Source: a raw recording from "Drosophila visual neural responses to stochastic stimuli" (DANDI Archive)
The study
The authors image neurons of the motion-detection circuit in the optic lobe of living Drosophila by two-photon microscopy while the flies view visual stimuli. They alter ion channel expression in single cell types to ask how the timing of excitatory and inhibitory inputs relates to the speed tuning of the direction-selective T4 and T5 cells.

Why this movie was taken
It is one recording of many, collected to measure the response dynamics of individual cell types in control and manipulated flies; it was not chosen for what it shows and may be uneventful. This is a control female (Mi4_GC6f, no manipulation listed). Mi4 neurons, inhibitory inputs to T4, express GCaMP6f (brighter when calcium rises; 930 nm excitation). Single greyscale fluorescence panel. Raw frames 4345-5124 of 11577, four averaged per frame: 195 frames, about 0.31 s apart, 0 to 59.69 s of clip time, assuming 13 Hz (the series header says 3 Hz, taken to be an error). Averaging blurs faster changes. The stimulus shown and its timing are not stored. Frames appear already motion-corrected, so jumps or black margins may occur; stripes or uniform flicker are probably stray stimulus light. 1 px smoothing, fixed contrast, no bleaching correction; scale and orientation unknown.

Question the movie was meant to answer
Does calcium in the Mi4 neurons change during this minute of the session, and if so when, where, and with what time course?

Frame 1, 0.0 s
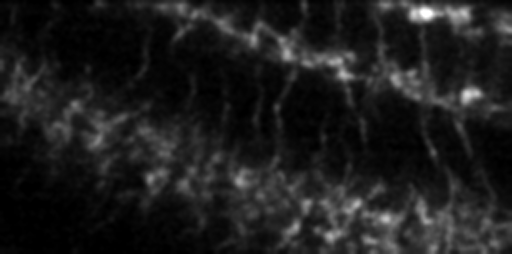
Mi4 neurons are columnar inhibitory cells of the medulla, roughly one per column and so one per point in visual space. Known anatomy puts their cell bodies at the medulla's outer edge, with one main neurite sending out arbors in the distal layers and again in proximal layers M8-M10, where their GABAergic terminals reach T4 dendrites. Here the arbors of neighbouring Mi4 cells merge into layered bands, with a thinner, beaded stratum on one side and a broader, tufted one on the other, joined by thin single neurites crossing a nearly label-free zone. The further bright patches beyond the thin stratum suggest it belongs to the distal arbors, and the broad band is then probably the proximal terminal zone, though orientation is not given.

In other recordings, Mi4 depolarizes to local brightening with slow, sustained kinetics, supplying delayed inhibition to T4. The experiment tests how such timing shapes speed tuning, and this control fly provides the reference.

GCaMP6f is already visible in arbors and fine neurites, so the cells' baseline can be followed. The brightest varicosities may hold more calcium, more indicator or simply more membrane; one frame cannot separate these. Activity will have to show as brightening and decay at fixed sites, column by column or across the whole layer.

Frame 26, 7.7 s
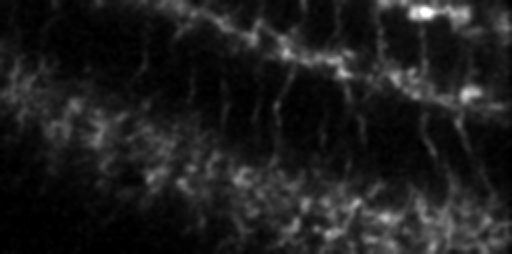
Mi4 calcium stays near its baseline over these eight seconds, with no column or layer showing a clear rise and decay. The brightest varicosities of the thin stratum, and the patches beyond it, hold nearly the same signal throughout. The broad, probably proximal arbors look slightly dimmer at the end, and some connecting neurites fade in places. But those neurites strengthen and weaken irregularly, segment by segment, which fits thin processes slipping in and out of the focal plane better than calcium spreading along a cell.

Mi4 is thought to signal mainly by graded potentials, so a steady level need not mean silent terminals: tonic calcium could sustain some GABA release. The cells may be seeing no effective brightening, or responding too weakly or briefly to survive averaging. Without the stimulus record, these remain guesses. The persistently bright varicosities now look more like sites rich in indicator or membrane, or with stably high calcium, than sites caught in a brief transient.

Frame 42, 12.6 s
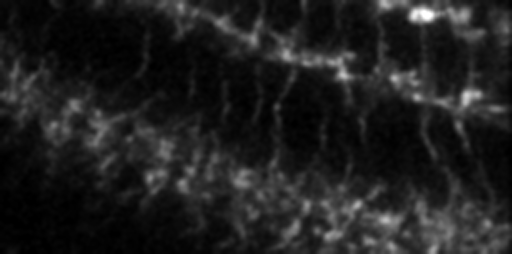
Mi4 calcium still shows no clear transient in these five seconds. The proximal arbors dim slightly and recover, staying within about 3% of their level, and the brightest distal varicosities hold. From about 11.7 s the dark regions outside the arbors begin to flicker together from frame to frame, probably stray light from a rapidly changing stimulus. If so, the fly was being stimulated while these Mi4 cells showed no matching rise.

What else changes, mostly in the last second or so, is which parts of the cells are in view. A neurite appears above the large varicosity of the thin stratum, and that varicosity now looks joined to the arbor beneath it. Far along the broad band, a slanting process sharpens, while the upper stretch of another neurite fades. Gains and losses together in separate cells fit a small shift of the brain in depth better than calcium entry, which should brighten processes without redrawing their outlines.

The shift helps with anatomy: the varicosity probably sits on a columnar neurite that crosses the thin stratum and continues toward the proximal arbors, as expected for Mi4. It also means that brightening at a single site cannot be taken as activity unless the local shape stays the same.

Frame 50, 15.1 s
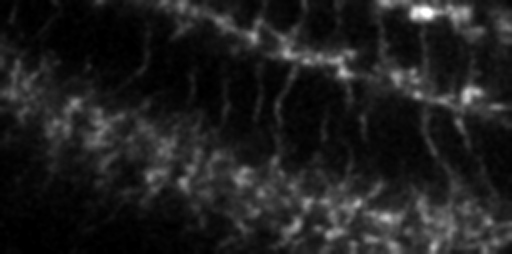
Mi4 calcium shows no transient here either: over these 2.5 seconds, no column or layer rises and decays. The brightest distal varicosities hold their level, and the proximal arbors vary only slightly between neighbouring frames.

The depth-shift reading gains support, because the changes are reversible and differ from cell to cell. The slanting process at the far end of the proximal band weakens, returns and is lost by the end. Over the same period, the hooked neurite nearby is repeatedly traceable farther toward the proximal arbors, and faint neurites appear beside it. Fine processes seem to be moving in and out of the optical section, probably with small brain movements.

For Mi4, the simplest reading is a steady calcium level with no detectable response. Whether this reflects an ineffective stimulus, or changes too small or brief to see after averaging, remains open.

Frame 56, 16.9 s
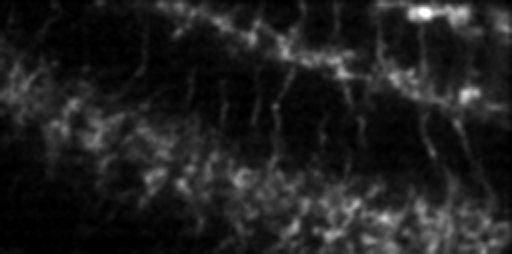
Mi4 calcium again shows no clear rise and decay in any column or layer. The brightest distal varicosities hold their level, and the proximal arbors become only about 3% brighter toward the end, too small a change to call a response.

The neurites look moved rather than activated. In one columnar neurite running to the proximal arbors, the middle stretch ends as a sharper bead while its join to the lower stretch becomes a gap; the same gap appeared at 15.7 s, and the join was more continuous in between. A calcium signal should brighten a neurite without repeatedly breaking and rejoining it, so the process is probably tilting through the optical section.

The two views with a gap lie 1.2 s apart, but this stretch of the cell is no more alike at that spacing than at others, so the movement shows no rhythm here. Irregular small shifts of the brain are enough to explain it. The Mi4 baseline therefore remains steady as far as this recording can resolve.

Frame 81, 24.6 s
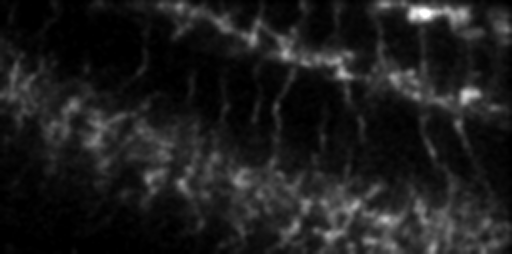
Mi4 calcium stays close to its baseline through nearly eight more seconds. Both layers brighten by a few percent around 17.2 s and are back within about a second and a half; this is too small and isolated to assign to calcium. The large distal varicosities otherwise keep their level, and the proximal arbors end slightly dimmer, by about a tenth beneath the thickest connecting neurites. The outermost of these neurites fades there too, so tilt out of the optical section explains this better than falling calcium.

The slanting process in the proximal band reappears by 19.4 s, weakens near 22.2 s and is clear again at the end, while the columnar neurite that had broken below its bead is rejoined.

After a quiet spell from about 16.5 s, the dark regions outside the arbors flicker strongly again from about 21.5 s, probably stray light from another bout of a rapidly varying stimulus. Neither Mi4 layer rises with it. Under such a stimulus each column may respond weakly and out of step with its neighbours, leaving fluctuations recoverable only by correlation with the stimulus. That is a guess.

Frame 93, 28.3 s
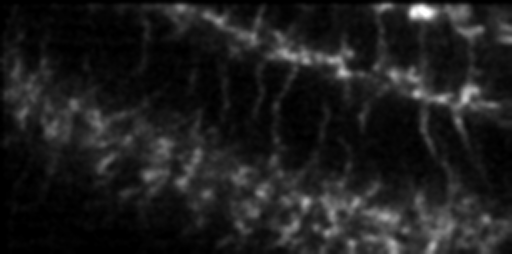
The brain appears to move abruptly here, bringing a different slice of the same Mi4 cells into the optical section. Until 28.0 s the cells mostly hold their baseline, apart from a single-frame displacement at 26.8 s, when a neurite shows above the large distal varicosity and is gone again at 27.1 s. Then, in one 0.3 s step to 28.3 s, outlines change in both layers at once. The neurite above the varicosity returns, and the varicosity visibly joins the arbor beneath it, as at 12.6 s. Between the layers, one neurite becomes a longer, continuous process while a neighbour loses its upper stretch, and the proximal arbors show a new pattern of tufts.

The distal stratum also brightens by about 8%, most clearly beside the varicosity, but its shape changes with it, so this cannot be counted as calcium entry. A response should brighten existing branches, not replace them. A twitch or postural movement by the fly is a likely cause, though the frames cannot show it. Until the earlier view returns, Mi4 signal here needs a new baseline; a small calcium change during the jump would be hidden.

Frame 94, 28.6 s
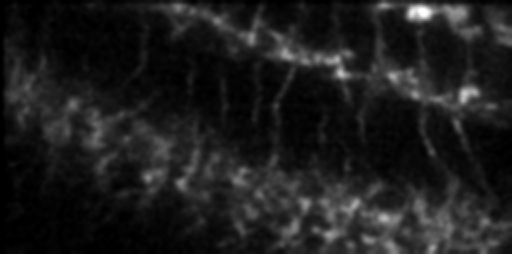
The Mi4 cells seem to be moving back toward their earlier position in the optical section, within one 0.3 s step, so the jump at 28.3 s looks like a brief displacement of the brain. The neurite above the large distal varicosity fades, and the varicosity again stands apart from the arbor beneath it while staying bright itself. The thick columnar neurite nearby regains its bead, with a weak join below. The process that had become long and continuous between the layers shrinks to a short stretch, while others lengthen.

The distal arbors also dim. GCaMP6f can decay appreciably in 0.3 s, so timing alone cannot exclude a falling calcium signal, but simultaneous gains and losses in neighbouring neurites favour movement. If the earlier view holds, the original baseline can serve again. The arbors show no brightening left over from the jump, so a large, slow Mi4 response hidden by it is unlikely, though a small or brief one remains possible.

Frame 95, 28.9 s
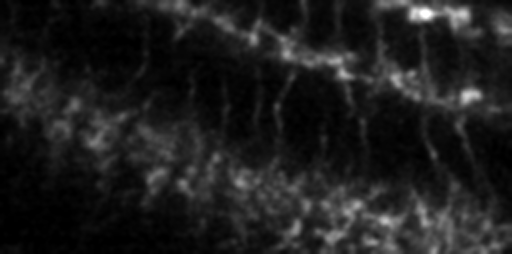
The Mi4 cells are still moving through the optical section, so the return at 28.6 s was not a settling, and my suggestion that the original baseline could serve again was premature. Within 0.3 s, neurites distal to the thin stratum swap: the faint one above the large varicosity disappears, its neighbour becomes a stronger line running into the stratum, and two more appear farther along. Between the layers, one neurite extends farther toward the proximal arbors, while the thick one keeps its bead but loses much of its lower stretch. The slanting processes in the proximal band also fade into blurred tufts.

Calcium would have to rise and fall in opposite directions in adjacent cells, and along one neurite, to produce this; tilt or depth movement of the brain explains it more simply. The large varicosity stays bright with only a slight change of outline, and neither layer brightens as a whole. No large Mi4 response is evident, but small ones cannot be judged until the tissue stabilizes.

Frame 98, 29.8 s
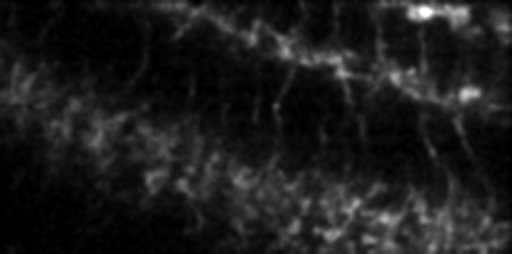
The Mi4 cells settle over this 0.9 s: the abrupt redrawing of their outlines stops, and most neurites stay where they were at 28.9 s, apart from small continuing drifts. This supports a brief brain movement followed by a slower recovery, probably relaxation after a twitch.

The thick neurite keeps its bead while its lower stretch gradually becomes traceable again, curving into a process that descends into the proximal arbors. This suggests that the two belong to one Mi4 cell, linking its column to its probable terminals. Meanwhile its neighbour loses its lower reach, the neurite distal to the thin stratum no longer runs clearly into it, and a slanting proximal process reappears.

The proximal arbors and several connecting neurites end slightly dimmer, but the brightest distal varicosities hold steady. A small calcium fall in the arbors cannot be excluded, though the mixed gains and losses still favour residual tilt. No column shows a response-like rise and decay.

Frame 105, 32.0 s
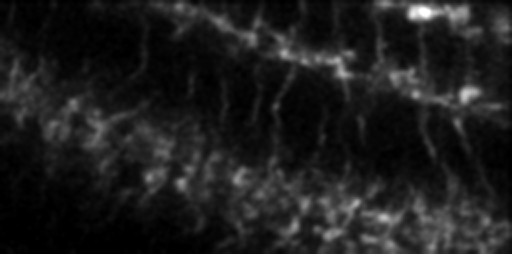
Mi4 signal in the proximal arbors sags and begins to recover after the displacement. Near 30.5 s the band is about 7% below its level at 27 s, and about 11% lower at the end farthest from the large distal varicosity; by 32.0 s much of this has been regained. The distal stratum falls less, by about 4%, and the large varicosity by only about 2%. A brief fall in terminal calcium is possible, but the dip accompanies residual displacement of the cells, so the band passing slightly out of focus is more likely. No site brightens and decays while keeping its shape.

Small movements continue. In the thick columnar neurite, the bead repeatedly sharpens and then draws out into a smoother streak, while the curved stretch below stays traceable. That persistence supports the idea that one Mi4 cell links both parts. The bead itself may be partly a bend crossing the optical section rather than a true varicosity.

At the far end of the proximal band, the slanting process is patchy until about 31.7 s, then becomes long and continuous, while the nearby hooked neurite grows clearer. Both return as the surrounding band recovers, which again fits cells coming back into focus.

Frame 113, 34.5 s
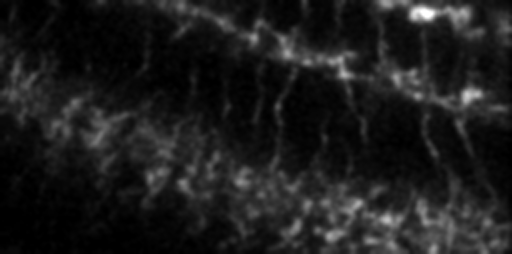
Mi4 calcium stays at baseline for another 2.5 seconds. The large distal varicosities hold their level, and the proximal arbors vary only slightly between neighbouring frames, with no site rising and decaying at constant shape.

Small tilts through the optical section still account for what changes, and one of them clarifies the anatomy. Midway along the thin stratum, a short neurite leaving the distal arbors and a separate piece nearer the proximal band become joined by the end, so the two fragments probably belong to one Mi4 cell. The neighbouring gap was therefore more likely out of focus than a break or a region of low calcium.

In the thick neurite, the link below the bead is clearest at 32.3–32.9 s, weakens at 33.2 s and partly returns. The slanting proximal process fades, lengthens briefly at 33.2 s and fades again, while the hooked neurite ends shorter. Such unsynchronised, reversible changes do not suggest a shared response, though weak signals in single columns could still be hidden.

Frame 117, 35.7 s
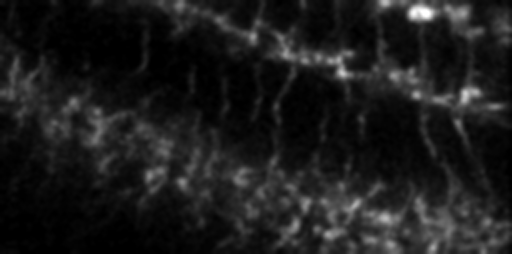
Mi4 calcium shows no rise here: the brightest distal varicosities stay within a few percent over this 1.2 s, and no part of the proximal arbors rises and decays at constant shape. Both layers are a little dimmer in the last frame.

The neurite that looked joined at 34.5 s separates into a short stub below the distal arbors and a detached lower piece by 34.8 s, and stays split. The two pieces may still belong to one Mi4 cell tilting through the optical section, but so brief a join could also be two processes overlapping, so I was too confident there. Meanwhile the neurite above the large distal varicosity gradually becomes traceable, while the varicosity itself does not brighten, which again points to focus rather than calcium.

The slanting proximal process seems to reach farther at 34.8 and 35.4 s than at 35.1 and 35.7 s, but in those two frames the dark regions brighten as well. Light added across the whole field, probably from a flickering stimulus, can lift a faint process into view without any change in the cell. The Mi4 arbors show no lasting brightening with these flashes.

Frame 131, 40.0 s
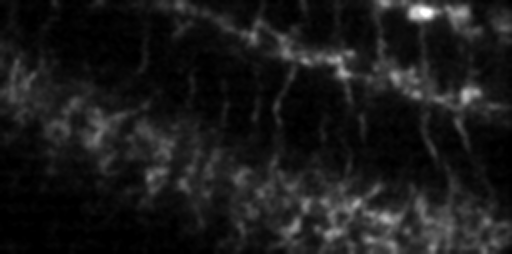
Mi4 fluorescence falls slowly across both layers for the first time in the clip. From about 36 s the signal declines smoothly, and by 40.0 s the proximal arbors are about 11% below their level at 32–35 s, the distal stratum about 12% and the large varicosity about 9%. The varicosity keeps its shape as it dims. A movement in depth alone should brighten some processes while dimming others, so a fall in tonic calcium becomes a real possibility, though weaker excitation or a slow drift in depth could also do it. Bleaching fits poorly, because the signal had been nearly stable for over half a minute.

The neurite above the large varicosity, which had just become traceable, mostly fades by 37.2 s and remains faint and patchy. The distal branch beside the varicosity dims by roughly a third, mainly by 37.8 s, far more than its surroundings, so this branch is probably also leaving the optical section.

Elsewhere, the short neurite below the middle of the thin stratum lengthens and shortens, ending long, while the slanting proximal process becomes more continuous from 38.5 s. These focus changes are superimposed on the general decline and are not Mi4 responses.

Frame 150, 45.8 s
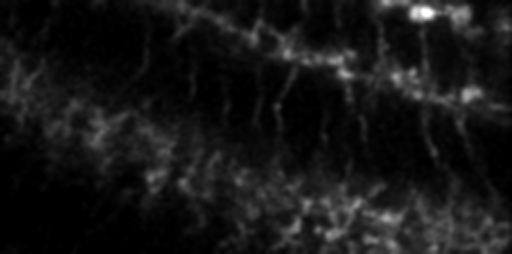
Mi4 fluorescence continues to fall throughout both layers. By about 45 s the proximal arbors are about 20% below their level at 32–35 s and the distal stratum about 18%; the large varicosity ends about 22% down, with its outline unchanged. Nearly every labelled site takes part. The cells could be losing tonic calcium together, which would weaken GABA release onto T4 if it occurs in the terminals. A drop in excitation or a slow depth drift could look similar without a calcium-insensitive marker. There is no rise before the fall, so it is not the decay of a visible response.

The dark regions outside the arbors flicker again from about 43 s, probably stray stimulus light, but the decline was already under way and neither layer rises with the flicker.

Two neurites lose their proximal reach while their upper parts stay clear. The central one keeps the bead at its bend that it has shown since the start, and the stretch below it mostly fades. The thick one keeps its bead, but its curved lower stretch, still traceable at 44.0 s, is weaker from 44.9 s. The hooked neurite varies in length and ends reaching farther, so tilt still alters individual processes on top of the shared dimming.

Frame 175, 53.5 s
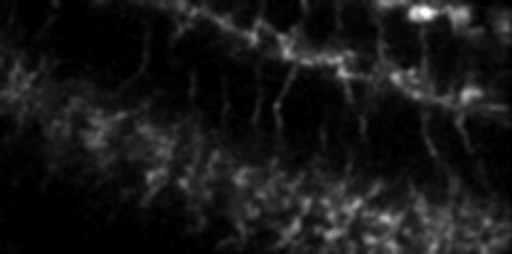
The general decline of Mi4 signal stops here, but the large distal varicosity follows its own course. Both layers level off after about 46 s, the proximal arbors some 17% and the distal stratum some 13% below their level at 32–35 s. The varicosity keeps dimming to about 28% below near 50.5 s, then brightens to about 18% below by 53.5 s, with its outline unchanged. Such a slow fall and turn at constant shape is what a calcium change in one process might look like, but the neurite beneath it fades over the same time, so a small depth shift confined to this edge of the field remains possible. A change in excitation alone would not make the varicosity and the arbors differ in time. No column shows a fast rise and decay.

The thick neurite keeps its bead, and its curved lower stretch, weak at 45.8 s, is traceable again at 49.8 and 53.5 s without arbor brightening, which supports tilt for that change. The neighbouring neurite beyond it loses most of its lower reach by the end, while the hooked neurite remains traceable.

The central neurite's bead stays at its bend even when the stretch below reaches farther at 48.3 and 51.1 s, which favours a real swelling. Its steady signal gives no evidence of a calcium transient.

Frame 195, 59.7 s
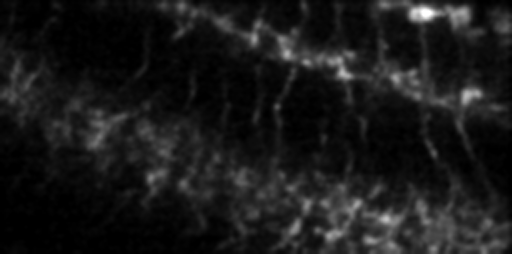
Mi4 signal recovers only in part and unevenly before the clip ends. The large distal varicosity climbs to about 12% below its level at 32–35 s and the distal stratum to about 7–8% below, while the proximal band stays about 16% down and its far end about 27%. Steady bleaching would not reverse in one place, and a simple change in excitation would not spare the proximal band, so local calcium, local depth or both must contribute. The frames cannot separate them.

Between 55.4 and 55.7 s the cells jump in the optical section, a smaller version of the displacement at 28.3 s: at 55.4 s a neurite shows above the varicosity, and one frame later it is gone. The neurite that had lost its lower reach at 53.5 s can be followed nearly to the proximal arbors at 55.7 s, fades at 56.6 s, returns at 57.5 s, weakens again and ends long. At 55.7 and 59.7 s it also looks joined to the varicosity, supporting the idea that one Mi4 cell links that varicosity to the probable terminal layer.

Across the minute, bouts of whole-field flicker recur about every 10 s, probably stray stimulus light, yet neither layer follows them. A large response locked to these bouts is therefore unlikely; small, column-specific signals would need the stimulus record.

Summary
Mi4 neurons are columnar medulla cells, known from other work to carry local brightness signals from distal arbors to proximal GABAergic terminals on T4 dendrites. Here, thin neurites cross the nearly label-free zone between a beaded, probably distal stratum and a broad, probably proximal terminal band. For 35 s the GCaMP6f signal in both layers varies by only a few percent, apart from a brief proximal dip near 30.5 s.

From about 36 s both layers dim together. By about 45 s the proximal arbors are about 20% and the distal stratum about 18% below their level at 32–35 s. The large distal varicosity keeps falling, to about 28% below near 50.5 s, then recovers to about 12% below by the end; the proximal band stays about 16% down.

Movement also changes which parts of the cells are in view: a one-frame displacement at 26.8 s, a jump at 28.3 s that settles by about 29.8 s, and a smaller jump between 55.4 and 55.7 s. Dark regions flicker in bouts about every 10 s, strongest near 12–16, 22–26, 31–36, 43–46 and 52–56 s, probably stray stimulus light.

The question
The movie answers the question partly. No column or layer shows a convincing fast rise and decay, and neither layer follows the flicker: its modulation at the 10 s period is about 1%, no larger than at neighbouring periods. In three of four other control recordings from this dataset, Mi4 signal does vary at about 10 s, by about 5–14%, so a response of that size would have been seen. The imaged columns may lie outside the effective stimulus, or respond too weakly.

There is one slow change, the fall from about 36 to 45 s, in nearly all labelled sites and with little change of outline in the varicosity. Falling tonic calcium could produce it, but so could weaker excitation or a slow depth drift; bleaching fits poorly after 35 s of near stability and with partial recovery. The changes at 28.3–28.9 s come with redrawn outlines and cannot be assigned to calcium. Steady fluorescence does not show that Mi4 was silent.

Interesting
Both layers fall together, but the distal stratum and varicosity recover more than the proximal band. Terminals might keep a lower tonic calcium than distal arbors, changing inhibition onto T4. My confidence is low, because local depth drift fits too. A calcium-insensitive red marker in the same cells, with volumetric imaging, would test it.

These cells do not follow flicker that is probably the stimulus, while Mi4 cells in other control flies do. A receptive-field mismatch is the more likely reason, a change in the fly's state less so. Mapping each column's receptive field before the stimulus would separate them.

The displacement near 28.3 s suggests a movement by the fly. Movement itself is moderately to highly likely; its cause is a guess. In other flies, octopamine and locomotor activity change the responses of motion-sensitive neurons (PMC3810598), so state could also shift Mi4 baseline. Filming the legs and abdomen during red-marker-corrected imaging, with octopamine signalling blocked in some flies, would test this.

